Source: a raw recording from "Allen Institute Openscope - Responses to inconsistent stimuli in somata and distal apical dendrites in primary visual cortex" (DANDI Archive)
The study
Mice were habituated over days to head-fixation and to visual sequences with consistent features. Inconsistent events were then introduced during two-photon imaging of pyramidal neurons in primary visual cortex, in cell bodies or distal apical dendrites of layer 2/3 or layer 5. The study asks how these compartments respond to pattern-violating stimuli and how this changes with experience.

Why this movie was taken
It is one of 50 sessions from 13 mice, not chosen for what it shows. Awake female, 79 days old, Rbp4-Cre_KL100;Camk2a-tTA;Ai93, on a running disc; layer 5 distal apical dendrites, 20 µm deep. GCaMP6f brightens when calcium rises. Left: fluorescence, fixed contrast. Right: dF/F against each pixel's clip median, 0% (black) to +73% (white); falls below baseline are not shown. Gabor images A, B, C, D, then grey, 0.3 s each, repeat every 1.5 s (first A at 1.1 s). Inconsistent images replace D at 15.6 and 17.1 s. Running is slow (1 to 2 cm/s) at about 16 to 22 and 42 to 44 s, otherwise near zero; pupil diameter 0.32 to 0.54 mm. 160 frames, 0 to 47.58 s; each averages 9 raw frames (about 0.3 s), blurring faster events. Pixels 1.04 µm. Motion-corrected by the authors, smoothed; bleaching uncorrected; view may be rotated or mirrored.

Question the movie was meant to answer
Does dendritic calcium change during the image sequences, inconsistent images or running, and if so where and when?

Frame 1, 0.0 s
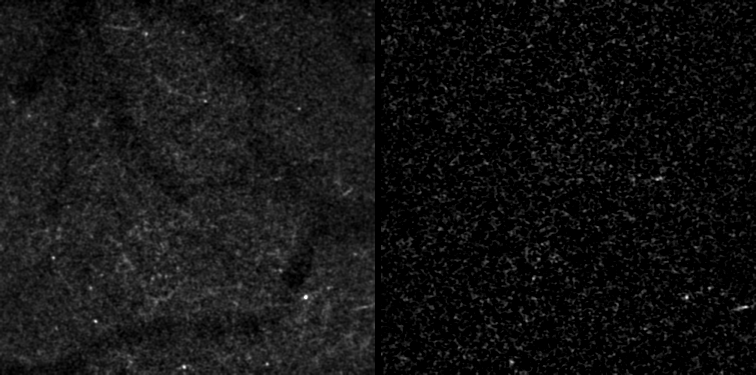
Layer 5 pyramidal neurons of primary visual cortex send their apical tufts up into layer 1, and this plane, 20 µm deep, cuts through those fine branches while the cell bodies lie hundreds of micrometres below. Branches running in the plane appear as short thin lines, and bright dots are probably branches crossing it, spines or varicosities. The dark bands and the oval gap are probably blood vessels or their shadows, which contain no GCaMP6f.

In other work, tufts receive long-range feedback and neuromodulatory input along with local inhibition. Their calcium rises through NMDA receptors and voltage-gated channels, during local dendritic spikes or when somatic spikes propagate back into the tuft. The experiment asks whether such signals follow the learned A-B-C-D sequence, its violations, or running.

At present most of the tuft is quiet, and the dF/F panel is largely fine speckle, as expected from photon noise in dim, thin processes. A few sites do stand well above their own baseline: a short segment between the vessels, a spot beside the oval gap, and a branch-shaped streak at the nearby field edge, which is more than twice its resting brightness. These suggest sparse calcium elevation in individual branches while the mouse is nearly still, before the clip's first A, so one frame cannot link them to a stimulus.

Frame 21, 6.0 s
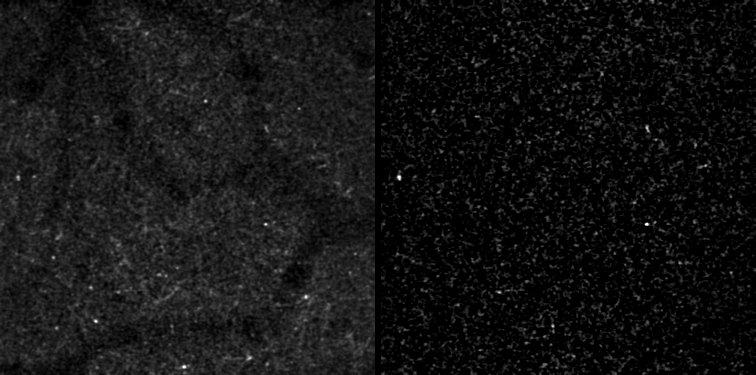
The tufts remain mostly quiet through the first consistent sequences, but one scattered set of sites loads with calcium together. The three sites active at the start have returned to near baseline by 0.9 s, and an isolated spot brightens at 2.1 s and is gone by 3.0 s. From 3.3 to 4.2 s a spot above the oval gap, a spot near the opposite field edge more than 250 µm away and short segments elsewhere rise about 30 to 50% above baseline, fall by 5.1 s, and rise together again at 6.0 s.

That joint return to the same places argues for a real, shared process rather than noise or unrelated synapses. The sites may be points where one neuron's tuft crosses the plane, loaded by back-propagating somatic spikes or a large tuft spike. In other layer 5 tufts of this area, calcium transients are usually tuft-wide and fewer than 3% are confined to one branch (PMC6974354). Several neurons sharing an input remain possible. Nothing else dims when the set brightens, so a depth change is a poor explanation.

The first burst spans C to the next A and the second begins near B, while 3.0 s, also near B, was quiet, so locking of this set to one image is not evident.

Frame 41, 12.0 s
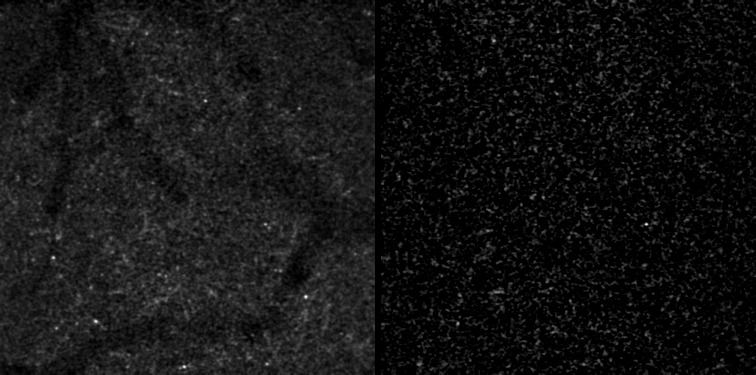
The tufts show no large branch event through four more consistent sequences with the mouse nearly still, yet the layer as a whole follows the sequence faintly. Averaged over the field, fluorescence has been about 3% higher around C than around D in every one of the seven cycles completed by 11.6 s, a change too small to see in single frames. The same swing occurs across the whole field and is much smaller inside the vessels, so it probably reflects weak calcium signals pooled from many layer 5 processes; light leaking from the screen would add equally everywhere. In layer 2/3 of this area, such pooled neuropil signals follow visual stimuli more reliably than single cells do (PMC5519560).

Individual sites behave differently. Calcium in the sites active at 6.0 s is back near baseline by 6.9 s. Another spot, near the field edge below the oval gap, rises at 8.1 s, close to D, and is gone by 9.0 s. The scattered set that includes the spot above the gap is active again at 11.7 s, near A, and the spot is still raised at 12.0 s. Its bursts have now begun near A, B and C, so its spiking probably varies from cycle to cycle rather than being driven by one image.

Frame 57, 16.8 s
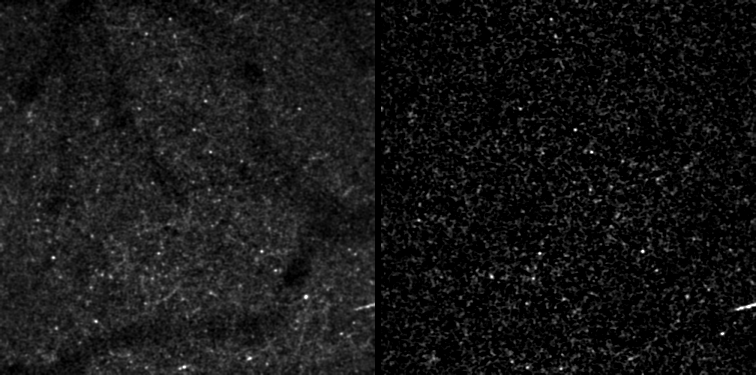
Calcium now rises at more sites than at any earlier sampled moment, and the whole layer begins to brighten. One branch at the field edge below the oval gap, at the place of the streak seen at 0.0 s, rises at 16.5 s and at 16.8 s reaches nearly three times its resting brightness along its length. Many isolated spots brighten across the plane, and field-wide fluorescence stands about 5% above its level before running. Between 13.5 and 15.3 s activity was still sparse, the scattered set that includes the spot above the gap firing once at 13.8 s. At 15.9 s, as the first inconsistent image ended, the tufts were almost quiet, so no prompt widespread response is evident.

The strong, elongated signal in the edge branch fits a dendritic calcium event, either locally generated or helped by somatic spikes. The diffuse rise fits arousal: the pupil begins to dilate in this period, and in other mice cholinergic and noradrenergic axons in layer 1 of sensory cortex become active with pupil dilation, before walking starts (PMC5105162). A delayed violation response and motor input at running onset (about 16 s) remain possible, and their overlap prevents separation. The second inconsistent image has not yet appeared.

The vessels keep their width and position, so new spots entering focus can explain little of this. One spot above the gap, close to the recurring one, was already bright at 15.3 s.

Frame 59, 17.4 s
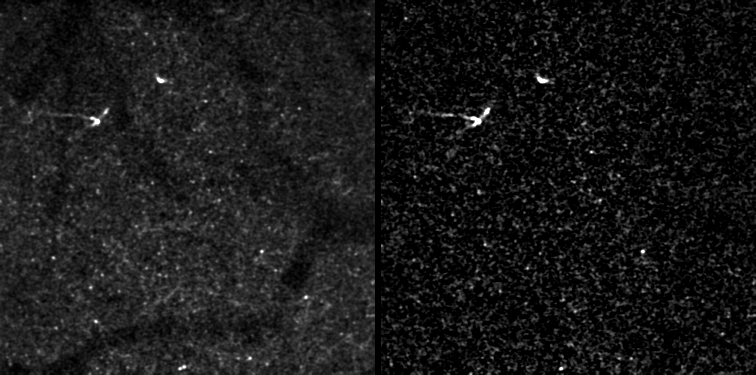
Calcium now rises strongly along one branching piece of tuft, the clearest dendritic event so far. It starts at a fork and one short arm at 17.1 s. By 17.4 s the fork is about three times its resting brightness, and a long thin arm toward the field edge is also lit. A second short segment about 70 µm away brightens in the same two frames, so the two probably belong to one tuft or share an input.

A signal spanning several arms suggests a regenerative dendritic spike or back-propagating somatic spikes, more than activity at a single synapse. The apparent spread may simply be thin arms crossing detection later. The edge branch has faded by 17.1 s, so different branches are active in turn while most stay quiet.

The rise begins around the onset of the second inconsistent image, during running, so neither can be assigned as the cause. The diffuse signal of the whole layer has also climbed to about 10% above rest by 17.4 s, having started before this image. The dot above the gap dims and returns, but the vessels and constant bright points hold steady, so the branched signal is not a change of focus.

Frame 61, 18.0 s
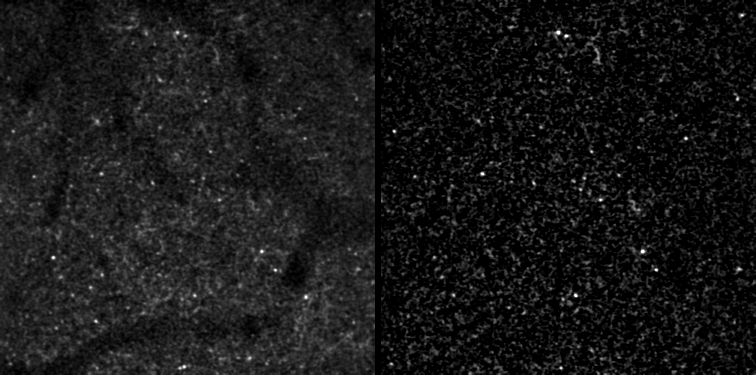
The forked tuft branch is now clearing its calcium, ending an event that lasted under about a second. By 17.7 s its long thin arm has dropped to background and only the fork and short arm remain, at about half their peak signal; by 18.0 s just a faint point is left. The second segment shrinks and fades in step, strengthening the idea that the two share a neuron or an input. So fast a fall suggests a short spike or burst, after which pumps and buffering probably restored calcium within GCaMP6f's own decay time; transgenic GCaMP6f has a half-decay near 140 ms in neurons of this area (PMC4177405). The thin arm may have vanished first because its signal was weakest.

The branch goes quiet through grey and the next A while running continues, so running alone does not sustain its activity. A curved segment and a pair of nearby spots rise together at 18.0 s, while other branches stay near rest, so they probably mark another small active tuft portion. The diffuse fluorescence of the layer stays about 10% above rest. It began to climb at about 16.5 s, before the second inconsistent image, and the pupil is dilated, so it fits arousal or running better than a response to that image.

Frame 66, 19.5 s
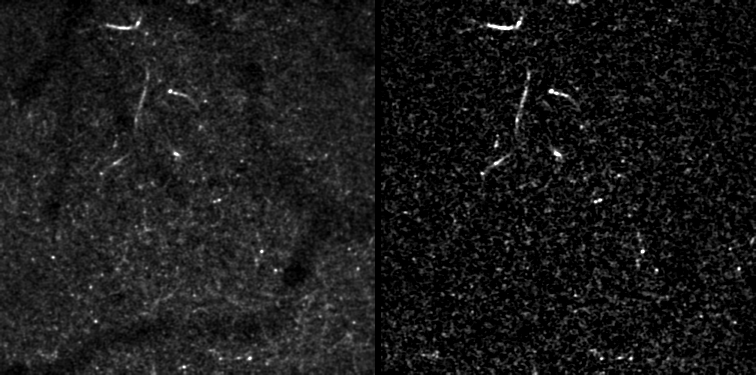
Several tuft branches load with calcium together, the most widespread branched event so far. After the forked branch cleared, the faint curved segment and paired spots faded by 18.9 s, and the tufts were almost quiet through 19.2 s. Within the next 0.3 s frame, a bent segment near the field edge, a long branch with an apparent continuation, a beaded branch and a short thick piece all brighten.

Their clustering and shared onset suggest one neuron's tuft surfacing in this plane at several points, probably driven by back-propagating somatic spikes or a large tuft spike. Neighbouring neurons sharing an input would look similar. Beading probably reflects varying branch thickness or depth. A depth shift alone is unlikely to reveal such bright branches.

The event falls around the A-to-B transition of a consistent sequence, about two seconds after the last inconsistent image ended and during running. Neither makes an obvious trigger, and most other tufts stay quiet.

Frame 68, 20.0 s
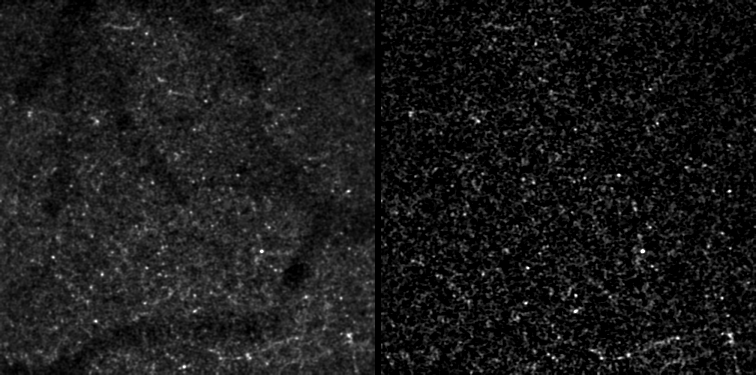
The clustered tuft branches hold or gain calcium for one more frame, then lose nearly all of it together. At 19.8 s, near C, the bent, long and beaded branches and the short thick piece are at two to three times their resting brightness, and a thin arm shows beside the thick piece. By 20.0 s, around the C-to-D transition, they have kept only about 12 to 23% of that signal.

The shared loss supports a common source, such as one neuron's tuft. A fall of this size within 0.3 s is near what GCaMP6f decay allows: with a half-decay near 140 ms in transgenic neurons of this area (PMC4177405), about a quarter should remain. The branches can still be made out faintly in raw fluorescence at their resting level, and the vessels have not moved, so they stayed in focus and their calcium really fell. The earlier view that depth movement contributed little to this event holds.

A long thin process near the opposite edge, with a bright cluster near its end, rises at 19.8 s, one frame after the clustered branches, and stays equally strong at 20.0 s while they go quiet. It probably belongs to another neuron. The forked branch of 17.4 s is also beginning to rise again at 20.0 s, and a spot above the gap stays bright.

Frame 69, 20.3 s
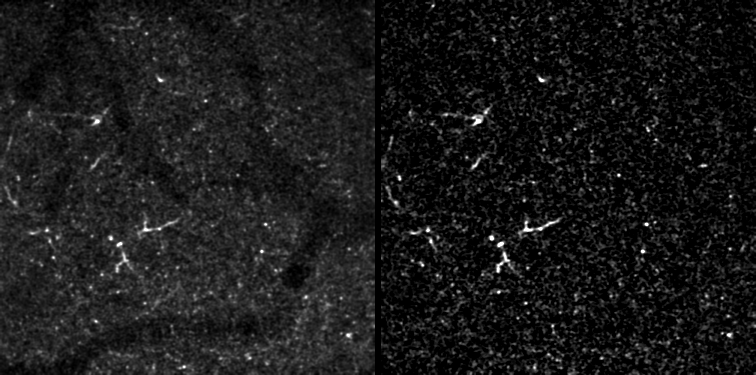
Several tuft branches load with calcium together across one half of the plane, in a burst at least as widespread as that at 19.5 s. Within one 0.3 s frame a Y-shaped branch with two bright blobs beside it, a branch with a long arm, and short segments near the field edge all rise from near rest to about twice their resting brightness.

The hooked piece with a thin trailing process is the forked branch of 17.4 s, active again: it has the same shape and place, and its second site lights with it. It had already begun to rise at 20.0 s, earlier than the rest, so it probably belongs to a different neuron that is active in the same period. The scattered set that includes the recurring spot above the gap also fires now, across the whole field. At least three groups with separate histories are thus active at once, which suggests an input or arousal state shared among neurons.

Shared onset over roughly 150 µm in the new group fits one layer 5 tuft crossing the plane repeatedly, driven by somatic spikes or a large tuft spike. Vessels and constant bright points stay as they were, favouring real calcium entry. The rise falls around the consistent D-to-grey transition, late in the running bout, so no trigger can be assigned.

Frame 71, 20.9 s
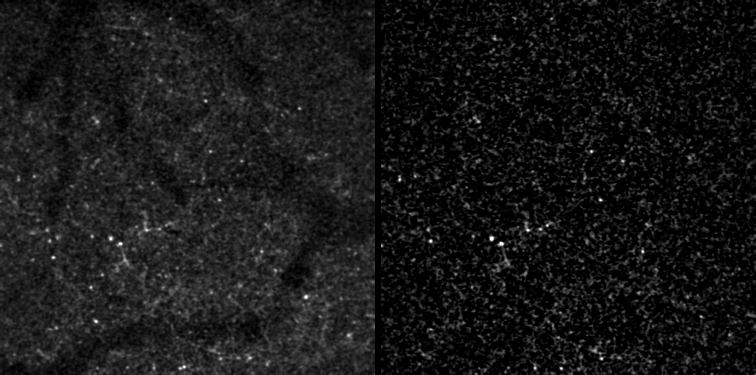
The active tuft branches gain calcium through grey, then lose most of it within one 0.3 s frame. At 20.6 s the Y-shaped branch, the branch with the long arm and the segments near the field edge are brighter and visible over more of their length. The forked branch with its hooked shape, which rose first, has instead passed its peak and lost its trailing process. The groups therefore differ in timing as separate neurons would; local differences in calcium entry could add to this.

By 20.9 s, near the A-to-B transition, the long arm is reduced to a few dots and the Y to a faint stem, keeping about a third of their signal, yet the two adjacent blobs remain bright at about half. Falls of this size are what GCaMP6f decay allows once spiking stops (half-decay near 140 ms in transgenic neurons of this area, PMC4177405), and branches in the same plane dim without new ones appearing, so no change of focus is needed. The blobs may outlast the rest because they started with the strongest signal, or because thicker branches clear calcium more slowly. No trigger is evident.

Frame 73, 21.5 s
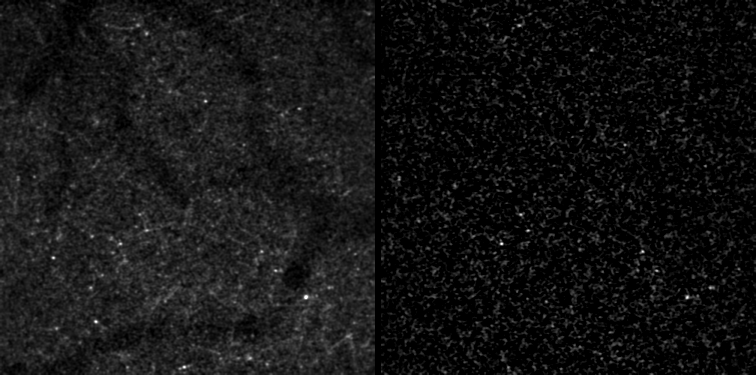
The tuft burst finishes clearing, and this half of the plane returns to near-silence. The two blobs outlast most of the Y-shaped branch but not equally: by 21.2 s one has dropped to background along with the stem, while its neighbour persists, shrinking and dimming by 21.5 s. The long arm keeps only a couple of small spots, and the field-edge segments fade to a weak trace, then disappear.

At 21.5 s the long arm is still faintly visible in raw fluorescence while barely exceeding its own baseline, so its calcium has really fallen rather than the branch having left focus. Pumps and buffering would leave the most strongly loaded spots until last. The diffuse fluorescence of the whole layer also drops, from about 8% above the clip's typical level at 21.2 s to about 1% at 21.5 s, as running ends and the pupil starts to constrict. With the vessels unchanged, this fits a falling arousal state withdrawing weak activity from many processes.

A spot below the oval gap now exceeds baseline, but it was already bright, so new activity is uncertain. The consistent B-to-D images evoke no widespread response visible in these frames.

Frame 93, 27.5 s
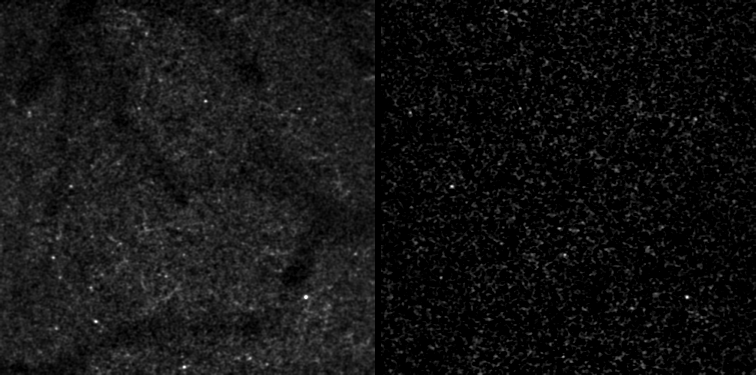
The tufts stay mostly quiet after running ends, apart from one strong burst in the scattered set of sites. From 22.1 to 22.7 s, starting near A, the spots above the oval gap, the spot at the opposite field edge and short segments between them rise together, to about twice their resting brightness at 22.4 s, and are near baseline by 23.0 to 23.6 s. They are the same sites that fired together at 3.3 to 4.2, 6.0 and 11.7 s, spread over about 350 µm. Nothing dims as they brighten and the vessels keep their outlines, so they have not simply entered focus. One neuron's tuft meeting the plane at many points, loaded by somatic spikes or a large tuft spike, would explain it best; tightly coupled neurons are the alternative. At 25.4 s, also near A-to-B, the set is silent, arguing against reliable drive by these images.

A separate spot near the field edge stays bright from 22.7 to 23.8 s, consistent with lingering or repeated local input, and the paired spots of 18.0 s return at 25.7 s. The spot below the gap exceeds baseline again at 27.5 s. Sparse activity has thus returned with stillness, and the diffuse layer-wide signal is back near its resting level, although one running bout cannot establish that running caused the bursts.

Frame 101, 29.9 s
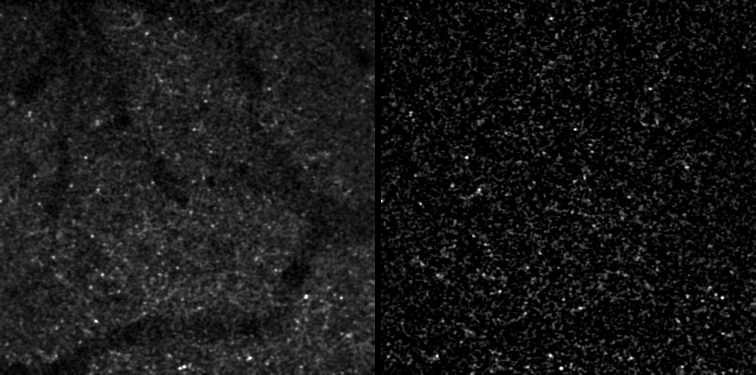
Calcium probably rises weakly across many tuft processes at once, without lighting any extended branch. The layer is almost silent at first, apart from isolated spots, one short segment at 28.7 s and weak firing of the scattered set at 28.4 s and again from 29.3 to 29.6 s. Field-wide fluorescence then climbs by about 13% between 29.0 and 29.9 s, and dots and short pieces exceed baseline in growing number, most clearly in the half of the plane with the oval gap.

No running is recorded, but the pupil widens from 0.36 mm (28 to 30 s) to 0.43 mm (30 to 32 s), so a spontaneous rise in arousal is the likeliest cause. In other work, pupil dilation during stillness accompanies noradrenergic and cholinergic axon activity in layer 1 (PMC5105162), and acetylcholine raises the responsiveness of layer 5 neurons of this area (PMC11281783). The vessels keep their outlines and the constant bright points their brightness, so a depth shift is less likely, though small movement cannot be excluded.

The climb is far larger than the few per cent by which the layer follows each image sequence, and it spans several images, so no image explains it. No branch-wide event like those during running appears.

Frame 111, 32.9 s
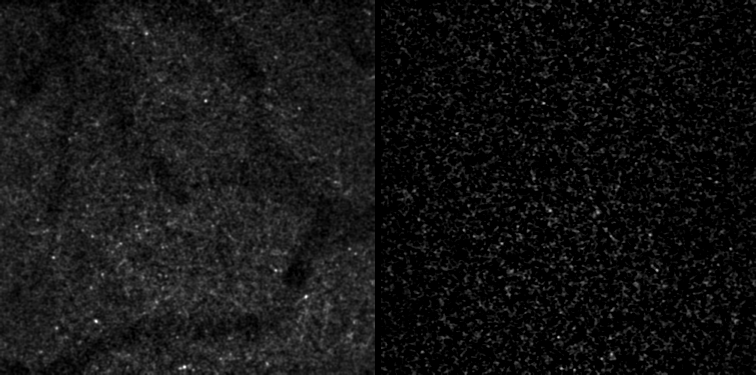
The forked branch beside the vessel, far from the oval gap, loads with calcium weakly and clears it, while other branches stay quiet. It is already raised at its fork at 30.5 s. At 30.8 s the fork and one short arm stand about 80% above rest, and its second site brightens with it, as at 17.4 and 20.3 s. By 31.1 s both are back near baseline. The arms lit are fewer than before, as expected if only the strongest-loaded parts of a weaker event pass detection. A brief back-propagating burst or small tuft spike could produce it, and a shared neuron or input for the two sites gains support.

The rise spans the image D presentation, but the site stays quiet after the next D at 32.3 s, so reliable drive by D is not supported. No running or inconsistent image accompanies it, so neither is needed for this branch to be active. At 32.0 s another short segment brightens at the field edge and fades by 32.3 s.

The diffuse rise that began at 29.3 s lasts until about 32.6 s, dipping once near 31 s, and falls to the resting level by 32.9 s. It has not developed into widespread branch events. The pupil is still wide (0.43 to 0.44 mm), so arousal and the diffuse signal do not match moment by moment.

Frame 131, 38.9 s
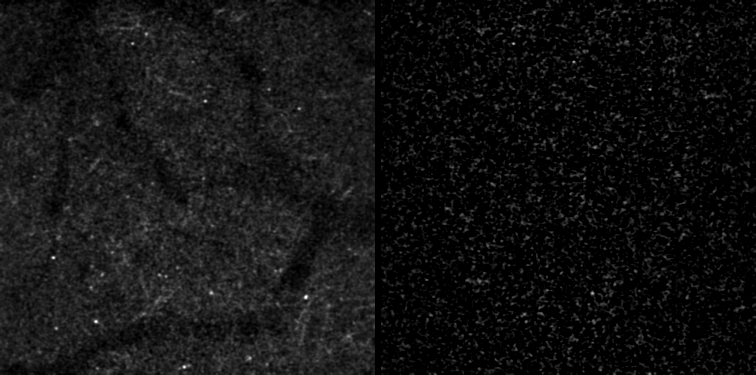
The tufts stay mostly quiet with the mouse nearly still, while calcium rises in a few small groups of sites, each firing as a unit, and no extended branch event appears. A group that includes the short segment lit at 0.0 s, a spot beside the gap and a beaded run rises at 34.7 s and again from 37.7 to 38.0 s, to about twice its resting brightness. The paired spots and curved segment near the field edge, active together at 18.0 s, are active together again from 35.9 to 36.2 s and gone by 36.5 s. The scattered set that includes the spot above the gap fires briefly at 36.8 s.

Repeated firing of the same separated sites fits a few tufts, each meeting the plane at several points, more than independent synaptic input at each spot. One spot between vessels is bright at 36.8 to 37.1 s and again by 38.0 s, fitting lingering or repeated local input. By 38.9 s almost everything is quiet, and the diffuse signal of the layer stays near rest.

The groups fire at different phases of the sequence and skip most cycles, near A-to-B at 35.9 s but not at 32.9 or 38.9 s, again arguing that the familiar images do not drive them reliably. The vessels keep their outlines, so depth changes are unlikely to explain the joint events.

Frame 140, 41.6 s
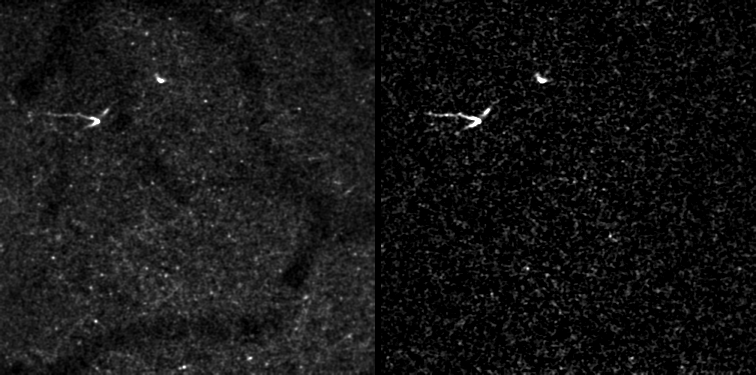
The forked branch loads strongly with calcium, its largest event since 17.4 s. Until then the layer is almost silent: a pair of spots near the field edge at 39.5 s and one brief firing of the scattered set at 39.8 s are gone by 40.1 s. At 41.3 s two faint spots mark the fork, and its second site brightens weakly. By 41.6 s the fork, its short arms and a long thin arm toward the edge are bright, the fork at about three times rest, as is the second site.

Shape, position and pairing are those of the 17.4 s event and of the smaller ones at 20.3 and 30.8 s. The same branches are therefore active again, supporting a shared neuron or input. The weak-then-strong rise fits a dendritic spike or back-propagating burst beginning late in the first frame.

The rise spans D-to-grey and grey-to-A of a consistent sequence, so an inconsistent image was not required. It also precedes recorded running at about 42 s, although arousal or preparation for movement could contribute: the diffuse signal of the layer begins to climb in the same frames. Vessels and constant bright points are unchanged, so shifting depth does not explain so strong a signal.

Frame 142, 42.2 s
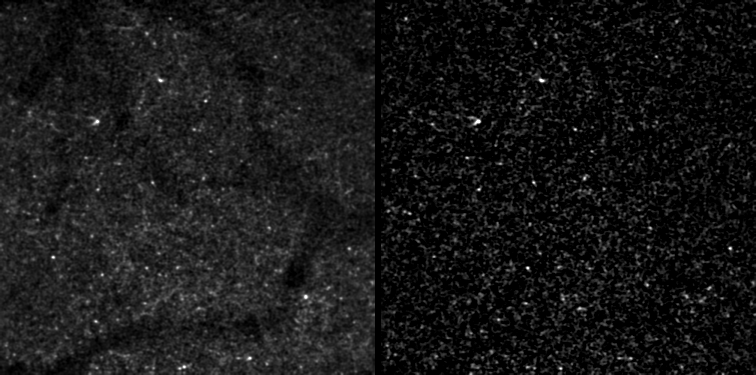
The forked tuft branch holds its calcium through image A and then loses most of it as B is shown. At 41.9 s the fork, its short arms and the long thin arm are still above baseline along nearly the same length, though slightly dimmer in raw fluorescence. By 42.2 s only the fork point and short stubs remain, with about a third of the signal, and the second site has shrunk in step. This repeats the paired decline seen after 17.4 s, strengthening the case for a shared neuron or input.

The slow-then-abrupt fall is what a brief burst followed by clearance should give: spiking or calcium entry probably continues into the first frame and stops before the second, after which pumps, buffering and GCaMP6f's fast decay remove the signal. No shift of focus is needed.

Running begins around now and the pupil widens. Field-wide fluorescence rises to about 11% above its level at 41.0 s, and scattered dots appear elsewhere. As in the first running bout and at 29.9 s, this diffuse rise fits arousal-related input to many tufts. The branch event fades as running starts, so running did not sustain it, and no other extended branch has yet joined in.

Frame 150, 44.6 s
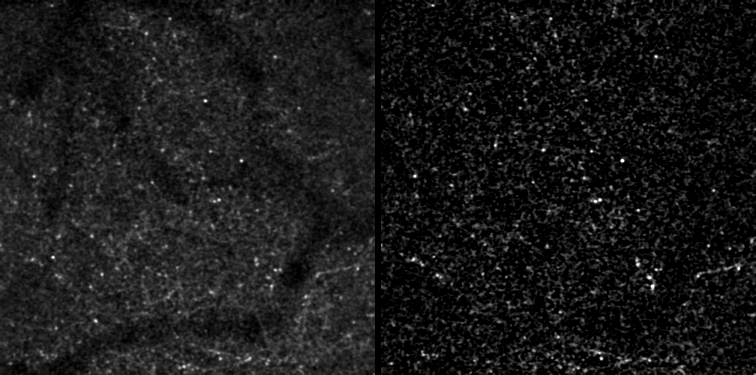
The forked tuft branch goes quiet and then probably fires a second, weaker burst during running. Its fork point and second site both reach background by 42.5 s, return together at 43.1 s to about a third of the earlier peak, dim at 43.4 s and are gone by 43.7 s. The vessels and constant bright points stay as they were, so hiding by depth movement is less likely than renewed calcium entry. Running therefore neither sustains this branch nor prevents it from firing.

A different set of branches brightens by 44.6 s. A long thin process beside the oval gap stands out toward the field edge, with a beaded cluster across the gap and short pieces at the opposite edge; several go from about 20% to more than twice rest within one frame. One or more tufts probably spiked. A central pair of spots, visible since 43.1 s, strengthens, suggesting more lasting local calcium.

The new rise falls near grey-to-A, about when running ends, so neither can be assigned as its trigger. Diffuse fluorescence stays about 10% above rest and the pupil is wide (0.54 mm), so the layer remains in the aroused state after running stops.

